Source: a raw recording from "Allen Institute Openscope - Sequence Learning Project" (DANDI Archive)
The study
Head-fixed mice on a running wheel passively watch three 2 s natural movie clips (A, B, C) while four visual cortical areas are imaged at two depths each. Random-order sessions precede and follow training on the fixed sequence A-B-C. The collection was made to study sequence prediction in cortex.

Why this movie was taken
One of many recordings, not chosen for its content; a random-order session with no earlier training on record. Awake male mouse, 101 days old, Cux2-CreERT2;Camk2a-tTA;Ai93(GCaMP6f), V1, 175 µm deep, two-photon, 28 min into the session. GCaMP6f in upper-layer excitatory neurons brightens when a cell fires. Left: fluorescence, fixed contrast. Right: dF/F against each pixel's median in this clip, 0% black to +42% white; flickering speckle is noise. 142 frames, 0 to 59.26 s, about 0.42 s apart, each averaging 4 raw frames; motion-corrected, smoothed; 1.21 µm pixels. Stimuli follow back to back, 2 s each. Grey onsets: -1.2, 10.8, 22.8, 36.9, 38.9, 52.9 s; A: 6.8, 18.8, 30.9, 40.9, 44.9, 58.9 s; B: 0.8, 2.8, 20.8, 32.9, 48.9, 56.9 s; C at the other 2 s steps. Running: 1-8 cm/s in the first 12 s, then about 0 until 57 s, then 4.

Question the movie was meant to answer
Which cells change brightness, when, and is there any relation to the clips, grey screen or running?

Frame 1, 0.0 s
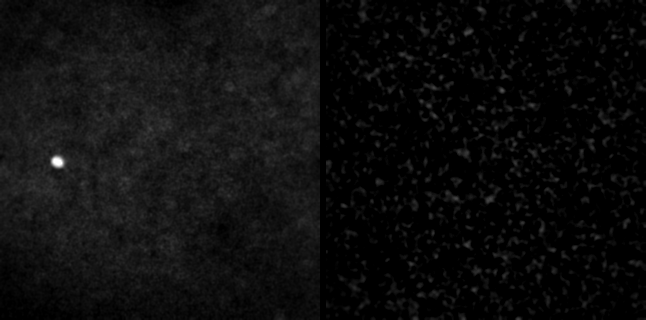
Layer 2/3 of primary visual cortex holds excitatory pyramidal neurons that receive input from layer 4, from neighbouring pyramidal cells and from higher visual areas, under strong local inhibition. In other work these cells fire sparsely, each preferring particular image features, and running often raises their responsiveness. Here they express GCaMP6f: spikes open voltage-gated calcium channels, calcium binds the sensor, and the cell brightens within about 0.1 s, then fades over several hundred milliseconds. At 0.42 s per frame, a short burst should therefore fill only one to a few frames. The recording tests which cells respond to clips A, B and C in random order, before any recorded sequence training.

The mouse is running and has been viewing grey for 1.2 s, with B due at 0.8 s. The population looks quiet: faint somata and ring-like outlines barely rise above diffuse neuropil fluorescence, and dF/F shows only weak scattered speckle, with no convincing soma-shaped transient. One compact, soma-sized body is intensely bright yet shows no matching dF/F rise, so it sits near its own median. It is probably a cell with sensor-filled nucleus or persistently high calcium, though non-neuronal autofluorescence is possible. Its brightness alone is not evidence of firing now.

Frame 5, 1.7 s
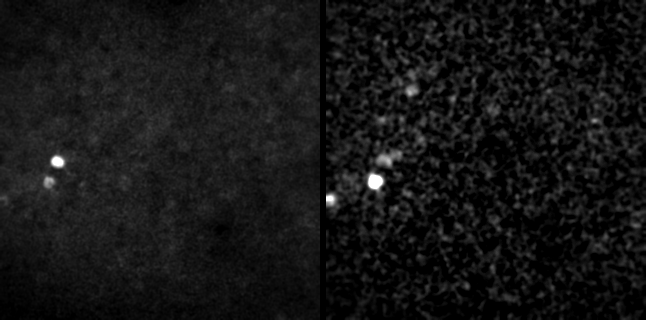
A few neurons fire one after another around the onset of B, while most of the layer stays quiet. The persistently bright cell goes first, in the 0.8 s frame: its soma rises sharply in dF/F and several dendrites light up around it. This is probably a burst, with back-propagating spikes opening dendritic calcium channels. The dendrites fade by 1.3 s, while the soma still holds about half its rise at 1.7 s, as expected when thin processes clear calcium faster than a large cell body. The branching processes identify it as a neuron, so autofluorescence no longer explains its brightness. Its rim rises more than its centre at first, which fits a nucleus already filled with bright sensor.

An adjacent cell begins rising at 1.3 s and is strong by 1.7 s, when another brightens at the field edge and a weaker one appears farther away. These later rises fit responses to different moments of B. The first cell's burst is too close to onset to assign at this sampling, and one presentation during running cannot separate clip from locomotion or spontaneous firing.

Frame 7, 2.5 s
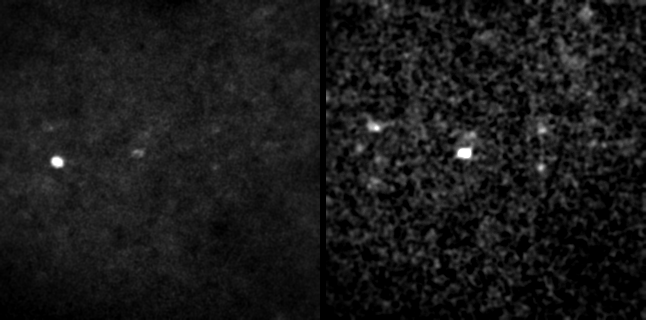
Activity passes to a different small set of neurons late in clip B, while the earlier ones return to baseline. The neighbour of the persistently bright cell is dimmer at 2.1 s and almost back to baseline by 2.5 s. The cell at the field edge is already down by 2.1 s. Both decays fit short bursts that stopped, with calcium then pumped out and GCaMP6f releasing it.

At 2.1 s no new cell stands out clearly. By 2.5 s, 1.7 s into B, a neuron nearer the middle of the field brightens strongly within one frame, with a weaker patch beside it that could be a dendrite or another cell. A second, smaller rise appears near the persistently bright cell, and two faint spots farther away are less certain.

This turnover fits sparse cells tuned to different moments of B, but spontaneous firing during running could look the same. B repeats at 2.8 s: clip-driven cells should recur at similar delays, the neighbour near 3.3-3.7 s and the central cell near 4.5 s.

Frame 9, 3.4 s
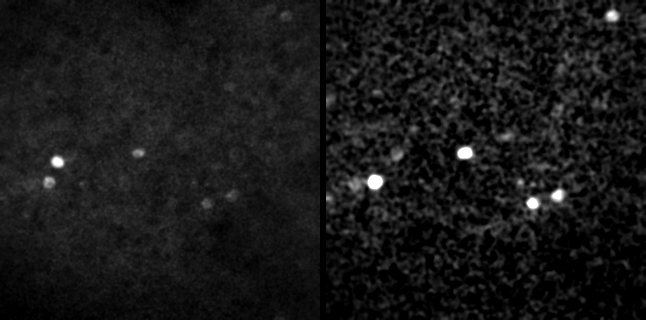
The second showing of B recruits several neurons within about 0.6 s, and one appears to pass the repeat test. The neighbour of the persistently bright cell is quiet at 2.9 s but strong by 3.4 s, close to its delay in the first B. That makes an early-B response more likely, although two showings during running are not proof. The persistently bright cell does not repeat its burst around onset, which weakens a reliable onset response.

Two nearby neurons farther across the field now fire almost together. One is already faintly raised at 2.9 s, only 0.1 s into B, so its drive may have begun before the repeat. A cell in the far corner also brightens at 3.4 s; it did not fire in the first B. The edge cell that did is only faintly raised, so its own repeat is still undecided.

The central neuron climbs until 2.9 s and stays high at 3.4 s, though dimmer in raw fluorescence. It probably kept spiking past 2.5 s, spanning the clip change, and is now clearing calcium. The weaker rise near the bright cell has ended.

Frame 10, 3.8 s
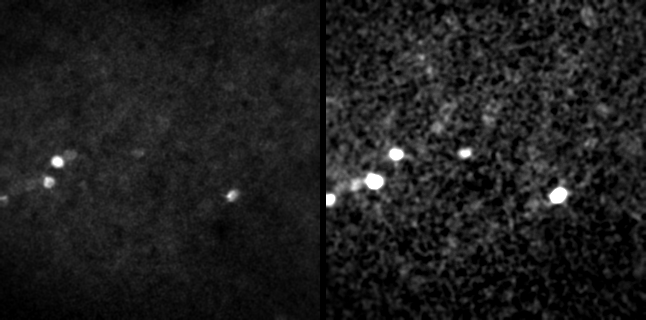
The early-B neuron fires harder, and the edge cell beside it now repeats too, which strengthens the case for clip-timed responses. The persistently bright cell's neighbour peaks at 3.8 s, 1.0 s into B, against 0.9 s in the first showing; if the match holds, it should fade by about 4.2 s. At the nearby field edge, the cell that fired 0.9 s into the first B flares again, about twice as strongly. A streak between the two strengthens, perhaps a dendrite carrying back-propagated spikes or another active cell.

On the other side of the bright cell, a neuron that was faint at 3.4 s now rises sharply. Neuropil across the field is also about 5% above its median, probably from many weakly active axons and dendrites while the animal runs and watches.

The pair farther away separates: one returns near baseline while its partner brightens strongly. Their near-synchrony was therefore brief, probably a few spikes in one and continued bursting in the other. The far-corner cell has gone quiet. The central neuron is fading, so a new rise near 4.5 s would be a cleaner test of its late-B response.

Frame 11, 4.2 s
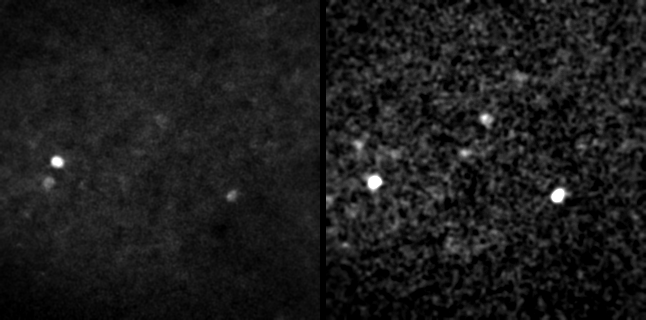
The early-B neuron starts to switch off on schedule, which makes its response to B more convincing. The persistently bright cell's neighbour dims clearly in raw fluorescence by 4.2 s, 1.4 s into B, as it did 1.3 s into the first showing. Its soma still saturates dF/F, so calcium clearance is under way but incomplete.

The nearby cell on the other side and the field-edge cell, both strong at 3.8 s, are almost back to baseline, so they probably fired only a few spikes. The streak has vanished with them. This fits a thin process clearing calcium quickly, but does not reveal which cell owned it.

The surviving partner of the distant pair also dims in raw fluorescence, so its burst has probably slowed or ended. The central neuron has fallen to a weak remnant, leaving a clear baseline for its test near 4.5 s. A neuron close to it, barely raised at 3.8 s, now brightens moderately; its link to B is unknown.

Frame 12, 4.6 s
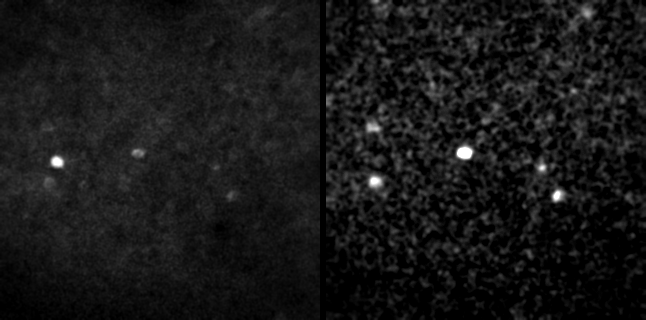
The central neuron passes its repeat test: from a weak remnant at 4.2 s it jumps to a saturating dF/F rise by 4.6 s, 1.8 s into B, against 1.7 s in the first showing. The fresh rise in raw fluorescence too means a new burst, not leftover calcium. With the early-B neighbour, two cells now mark different moments of the same clip, as expected if each is driven by particular image features. Both showings came during running, but steady locomotion alone would not readily explain two separate matching delays.

The early-B neighbour and the surviving partner of the distant pair keep dimming, consistent with calcium clearance after spiking stops. The neuron that rose moderately at 4.2 s is already near baseline, so it probably fired only briefly. Weaker rises appear near the persistently bright cell, perhaps the one seen at 2.5 s, and near the distant pair.

C follows at 4.8 s. B-selective cells should fade, then recur near 21.3-21.7 s and 22.5 s.

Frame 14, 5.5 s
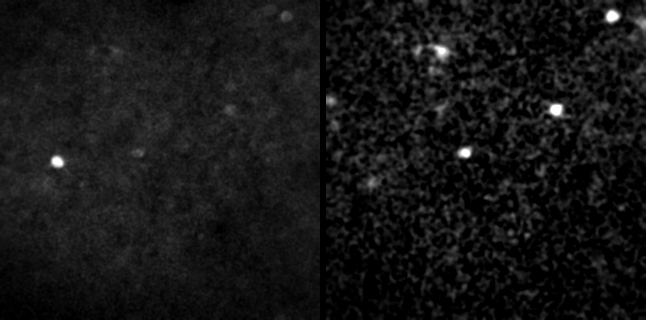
Clip C, which starts at 4.8 s, coincides with a new set of active neurons as the B-linked ones switch off. A cell in the far corner is partly raised at 5.0 s and saturates dF/F by 5.5 s, with a ring-like soma in raw fluorescence, as expected when GCaMP6f fills cytoplasm but not nucleus. It also fired 0.6 s into B at 3.4 s, so it is not specific to C. A second cell goes from faint to saturating over the same interval, and an irregular patch flares by 5.5 s, perhaps a soma with a dendrite or several adjoining processes. These two are the better candidates for early C, whose next showing at 8.8 s should recall them near 9.5 s.

The central neuron climbs a little further by 5.0 s, then dims by 5.5 s. It also outlasted the first B, which was followed by B rather than C, so its burst probably belongs to late B, not to the clip that follows. The early-B neighbour and the surviving partner of the distant pair are back near baseline.

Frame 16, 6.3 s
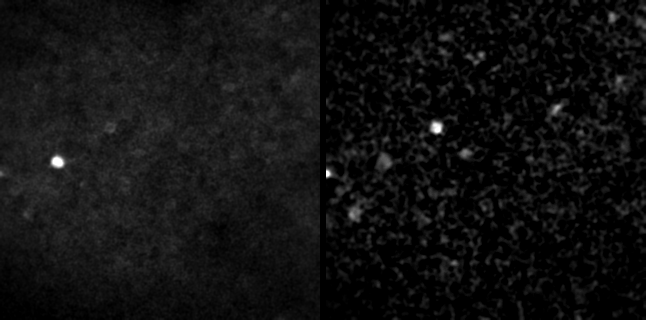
The layer swaps one small active set for another halfway through C. The far-corner cell, the second early-C cell and the irregular patch all drop out of saturation by 5.9 s and are weak by 6.3 s, so they probably fired brief bursts. Their decay over one to two frames fits calcium clearance and GCaMP6f unbinding. The central neuron also falls to a faint remnant, consistent with its late-B burst having ended.

By 6.3 s, 1.5 s into C, a neuron between the central cell and the persistently bright one goes from baseline to a strong rise in one frame, showing a ring-like soma. It had risen weakly in B at 3.8 s. A cell at the field edge flares with it, about 30 µm from the edge cell of early B and therefore a different neuron. If C drives them, they should recur near 10.3 s.

The persistently bright cell and another neuron near it rise modestly at both 5.9 and 6.3 s, probably from a few spikes; any link to C is unproven.

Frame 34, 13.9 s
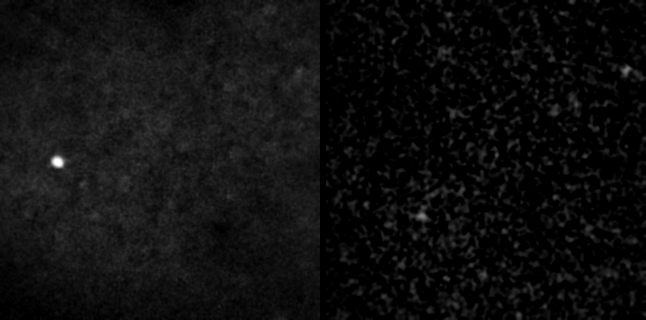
The layer passes through small sets in A and C, and two cells become credible early-C responders. Two distant neurons fire together at 7.1 s, 0.3 s into A, and fade by 8.0 s. Another, 1.2 s into A, fires with the far-corner cell, and a further cell is raised from 8.4 to 8.8 s, probably by late A. A should recall the first pair near 19.1 s.

The next C brings back the far-corner cell and the second early-C cell at 9.2 s, on the predicted delay, though the irregular patch fails. Mid-C recalls a weak neuron first raised at 5.9-6.3 s. A new mid-field neuron climbs from 10.5 s and saturates dF/F at 10.9 s, so late C is its likelier trigger than the grey just starting.

Grey soon quiets the layer, probably because patterned visual drive is gone, but one neuron fires at 12.6 s without a clip. At 13.4 s, 0.6 s into the following C, the second early-C cell rises a third time and a far-edge neuron bursts strongly; both are nearly gone by 13.9 s. Running has now stopped, so C can evidently drive firing at rest. The strong 6.3 s cells did not clearly repeat.

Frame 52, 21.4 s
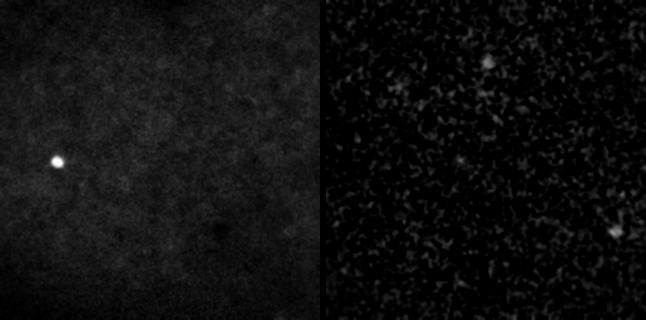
With the mouse now still, C drives two neurons repeatedly at fixed moments. A mid-field neuron, first seen at 10.9 s, fires as three successive Cs end (14.7, 16.8 and 18.9 s), rising 32-57%. Grey, C, C and A followed these four endings, so late C is a likelier trigger than the incoming images. The far-edge neuron of 13.4 s fires again 0.8 s into C at 15.6 s, and more weakly 0.4-0.9 s into the next C. Each neuron probably detects image features that appear at its moment of the clip.

Other candidates fail. The strong 6.3 s cells stay silent through these Cs, and the distant pair of 7.1 s does not return early in A. The far-corner cell saturates at 20.2 s, 1.4 s into A, near its 1.2 s delay in the first A. It has also fired in B and C, so it may follow a feature common to several clips, or simply fire often.

The early-B neighbour of the persistently bright cell is quiet 0.6 s into B at 21.4 s, though it was strong at that delay at 3.4 s. Its drive may depend on running or arousal, or vary by trial. Two different cells rise moderately.

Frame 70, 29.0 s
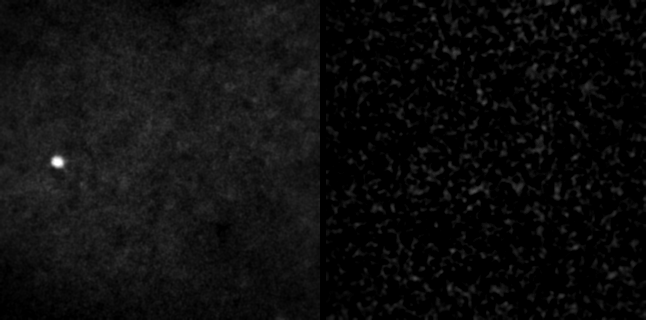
Late B briefly recruits two neurons, grey quiets the layer, and early C again calls up the far-edge cell. At 22.7 s, 1.9 s into B, a distant soma that last fired in A at 8.0 s saturates dF/F. The late-B central neuron also rises, at its usual delay but by only about 20%, against 126-196% while the mouse ran. The early-B neighbour stays silent through the whole clip. By 1.2 s into grey all are at baseline, consistent with lost visual drive and calcium clearance.

A neuron near the persistently bright cell then fires at 24.8 s, in the last grey frame, and is already fading when C begins. It was therefore probably spontaneous. The far-edge neuron rises 0.3-0.7 s into C at 25.2 s and again 0.4-0.8 s into the next C, so it has now followed five showings in a row. The far-corner cell bursts at 26.9 s, on the change from C to C.

The late-C neuron is silent at the end of both Cs. After three consecutive responses, that looks more like lapsed or adapted drive than coincidence, though chance cannot be excluded.

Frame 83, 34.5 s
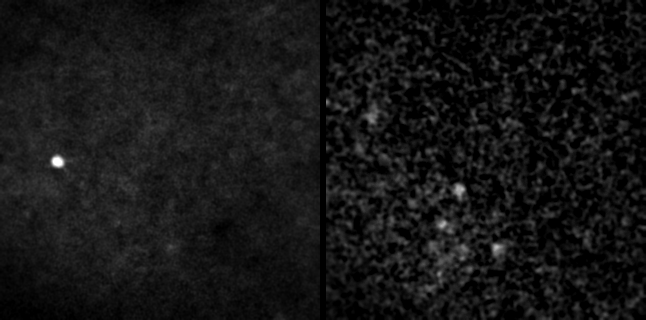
The layer stays sparse through C, A and early B, with some familiar cells returning, then neuropil and a local group brighten in B. At 29.4 s, 0.5 s into C, the far-edge and second early-C cells both rise weakly, near their earlier delays. At 31.1 s, 0.2 s into A, one of the distant pair of 7.1 s fires again, its first return at that delay. The far-corner cell rises about 1 s into A, as it had 1.2-1.4 s into two earlier As. A new cell is raised at 32.4 s. The cell active late in the first A does not return. The early-B neighbour of the persistently bright cell stays silent, which still fits drive that depends on running or arousal.

From 34.0 s neuropil climbs about 2%, and by 34.5 s, 1.6 s into B, it is about 3% up overall and 4% in the quadrant holding most of about four soma-sized rises. Shared input to axons and dendrites would explain such a rise, and the fine pattern of the tissue stays the same, so a shift in depth is not needed. The one nearest the middle lies about 45 µm from the late-B central neuron, which is still at baseline.

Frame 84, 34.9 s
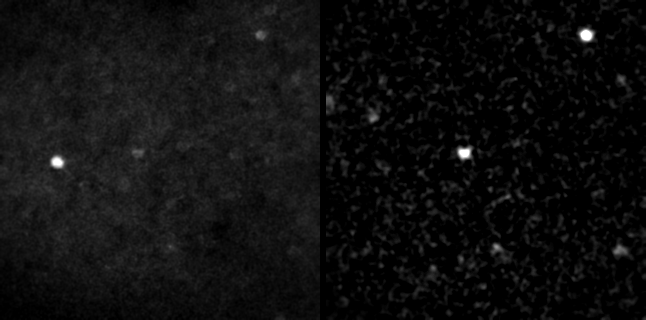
Two neurons fire strongly at the end of B, both at the delay they showed in the previous B, while the diffuse activation collapses. The mid-field soma is the late-B central neuron, rising by about 50% 2.0 s after B began; the far-corner region holds the distant soma that fired with it at 22.7 s. Both go from baseline to a saturating dF/F rise in one frame and brighten in raw fluorescence, so these are convincing bursts. C has only just begun, and visual delay plus sensor rise time make late B the likelier drive. The central neuron has now marked the end of all four Bs shown, two of them at rest, so its response does not require running.

The diffuse rise and two of the 34.5 s spots are gone; the other two linger weakly, as expected for residual calcium. Loss within 0.4 s is compatible with GCaMP6f after weak firing: strong somatic transients in this recording typically lose about 60% in one frame, and some lose more. The neuropil may therefore have carried a brief volley of shared input, although a slight movement cannot be ruled out.

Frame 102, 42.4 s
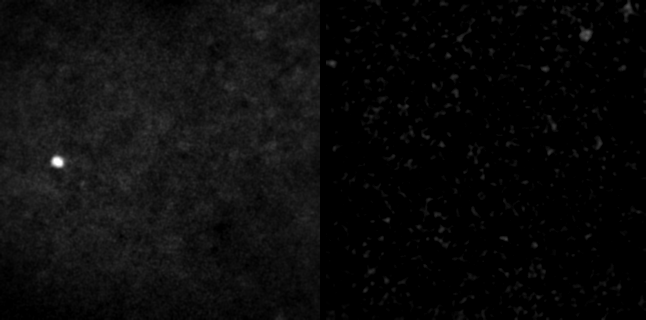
The layer finishes C with only weak activity and then goes almost quiet through 4 s of grey, probably because patterned visual drive is gone. The two cells that burst at the B-C change are at baseline by 36.1 s, as expected for calcium clearance once spiking stops. The far-edge early-C neuron gives only a small rise at 35.3 s. A neuron beside the persistently bright cell rises at 35.7-36.1 s, 0.8-1.2 s into C; it had also risen 0.9 s into C at 17.7 s, so it may follow mid-C. The late-C neuron stays silent.

Grey does not abolish firing. A weak soma rises about 0.5 s in, and a small bright spot flares at 39.1 s just after the second grey starts. None is clear at 38.7 s. At 39.9 s another cell rises moderately; it had also risen in grey at 24.4 s and weakly at 34.9 s, so it fires without a clip.

Early A recruits no clear cell, including the distant pair of 7.1 s. At 42.4 s, 1.5 s into A, the distant soma that burst at 34.9 s rises weakly. It fired 1.2 s into the first A as well, so it is not strictly B-selective.

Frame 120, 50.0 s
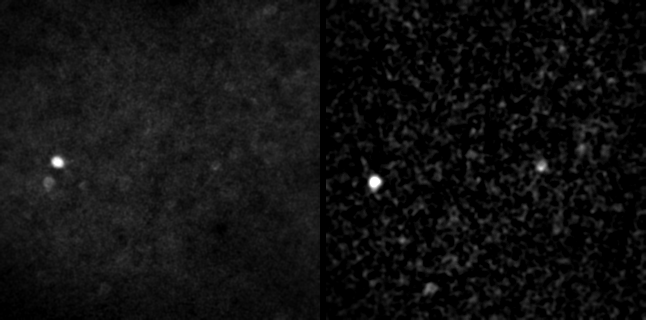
The early-B neuron returns while the mouse is still. Beside the persistently bright cell, the early-B neighbour bursts at 49.6 s, 0.7 s into B, rising about 95%, and is already fading at 50.0 s, though still saturated in dF/F. The delay matches its running trials, so running is not required. In the two preceding Bs it stayed silent throughout, so at rest its response is unreliable from trial to trial. Two other somata rise moderately with it, one far across the field that also rose 1.1 s into B at 21.9 s.

Early C recalled known cells before that. At 43.3 s, 0.4 s into C, the far-corner cell bursts while the far-edge and second early-C cells rise weakly. At 47.5 s, 0.6 s into the next C, the second early-C cell fires strongly, its sixth C at this delay, with a rise in the irregular patch that accompanied it at 5.5 s. All are near baseline by 48.8 s, so their bursts were probably short. The far-edge cell misses that showing. Activity between these Cs is sparse, with one brief rise 0.9 s into A at 45.8 s. A different mid-field cell rises late in C at 48.8 s.

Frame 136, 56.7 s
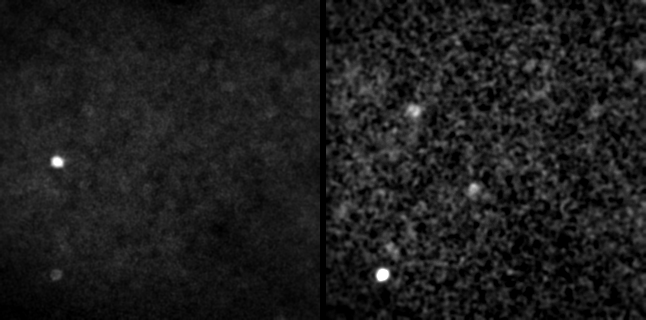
The end of B again recruits the late-B neurons, then the persistently bright cell bursts and grey quiets the layer. At 50.9 s, 2.0 s after B began, the central neuron and the distant soma that fired with it at 22.7 and 34.9 s rise together by 40-50%. The early-B neighbour had peaked at 49.6 s, so early and late cells keep their order at rest. At 51.7 s, 0.8 s into C, the bright cell and several dendrites rise together, as in its 0.8 s burst, probably from back-propagating spikes. Its earlier burst came around B onset, so it does not appear tied to one clip moment. Only a weak remnant survives in grey.

The next C brings back the far-edge cell at 55.5 s, 0.6 s in. By 56.7 s, 1.8 s into C, a ring-like soma that had risen modestly near the end of earlier Cs saturates dF/F. The late-C mid-field neuron is also rising, after missing every C since 18.9 s. Neuropil climbs by 5% across the field just before running is recorded from about 57 s. Rising arousal could drive it and help restore the late-C responses; movement as the mouse prepares to run remains possible.

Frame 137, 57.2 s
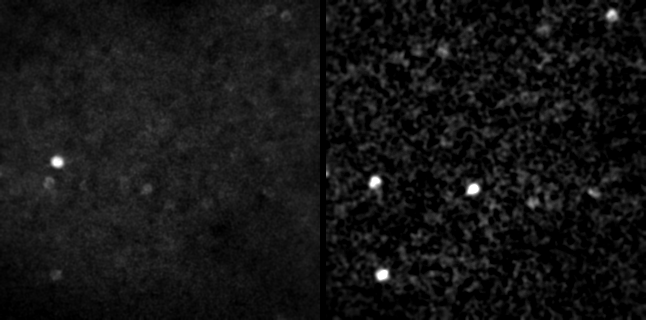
Several neurons fire together as C gives way to B and running resumes. The mid-field soma, moderately raised at 56.7 s, saturates dF/F at 57.2 s; it is the late-C neuron of 10.9-18.9 s, so late C rather than B is its likely drive. The other late-C soma that saturated at 56.7 s stays high, through further spikes or slow calcium clearance. The early-B neighbour of the persistently bright cell rises by about 45%, earlier than its usual 0.7-1.0 s peak, and the far-corner cell joins it in the same frame. B is only 0.3 s old, so B onset and locomotion-related arousal both remain possible triggers for these two. Returning arousal would also explain why the late-C neuron responds after missing the seven Cs before this one.

The neuropil rise falls by more than half but does not vanish, remaining about 2% above its median. A partial fall like this fits fading shared activity at least as well as brain movement. One soma moderately raised at 56.7 s has returned to baseline, so any firing there was brief.

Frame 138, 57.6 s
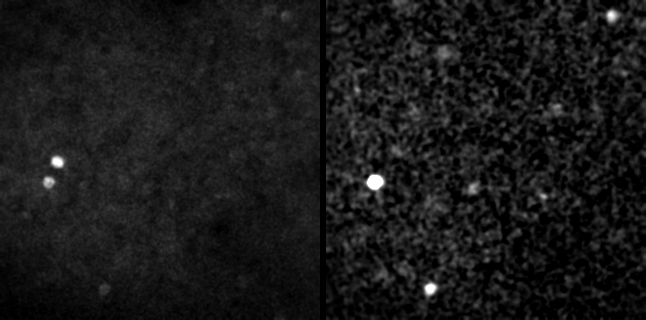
The early-B neuron beside the persistently bright cell fires harder as B unfolds: it rises to about 165% by 57.6 s, 0.7 s into B. It is the same neighbour, and the continued climb fits its early-B response, although its rise at 0.3 s began somewhat early. At the same delay at rest it was silent in two Bs and reached about 95% in the third, so running or arousal may make this response stronger, earlier or more reliable without being essential.

The late-C mid-field cell falls to a weak remnant and the soma that had been saturated since 56.7 s returns to baseline, so both bursts probably ended near the clip change and their calcium cleared. The far-corner cell holds its level. A neuron near the field edge goes from baseline to a saturating rise; it also rose weakly 0.7-1.5 s into the previous B, which makes it a candidate for early B. Locomotion could also have strengthened it. Neuropil rises again to 3-4%, as it did during the first two Bs, when the mouse was also running.

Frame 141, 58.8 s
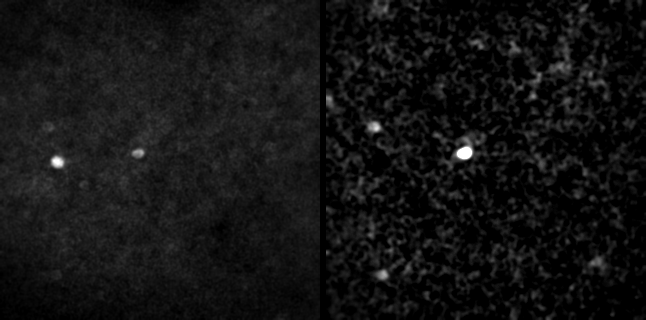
Activity passes from the early-B neuron to the central neuron late in B, the same order as in both earlier running trials and in the still trial at 49.6-50.9 s. The early-B neighbour of the persistently bright cell still saturates dF/F at 58.0 s but is already dimmer in raw fluorescence. It is weak by 58.4 s and gone by 58.8 s, so its spiking probably stopped near 1 s into B and its calcium then cleared. The field-edge and far-corner cells fade alongside it.

By 58.8 s, 1.9 s into B and just before A, the late-B central neuron jumps from baseline to about 130%, with a weak patch beside it. It has now fired at the end of all six Bs, which strongly supports clip-timed drive. Its rise was 126-196% in the earlier running trials but only about 20-50% in the three still ones, so running or arousal probably raises its gain. The smaller rise near the bright cell seen at 2.5 and 4.6 s returns as well. The distant soma that joined the central neuron in all three still Bs is silent, so behavioural state may change which cells respond, as well as how strongly.

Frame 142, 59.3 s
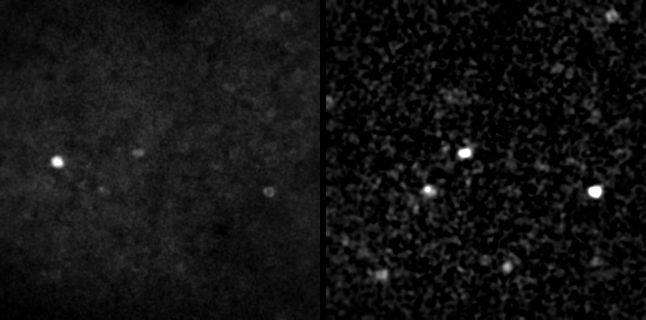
Clip A recalls the neurons of its first showing as B ends, while the late-B neuron begins to clear its calcium. The central soma still saturates dF/F but is about half as bright in raw fluorescence change, so its spiking has probably slowed or stopped. As in the running trials, its signal outlasts B, this time into A, supporting late-B drive rather than the next clip. The smaller rise near the persistently bright cell has gone.

A distant soma jumps from baseline to saturation 0.4 s into A, with the ring expected when GCaMP6f is excluded from the nucleus. It is the same neuron that fired 0.3 s into A at 7.1 s and 0.2 s into A at 31.1 s, so an early-A response is now the best reading. Its partner of 7.1 s is weakly raised too. The pair was silent in the As at 18.8, 40.9 and 44.9 s, so the response is unreliable, and running could have helped it. A smaller spot flares between the central and bright cells, perhaps a dendrite or a soma only grazed by the focal plane. The clip ends before A can test any of them again.

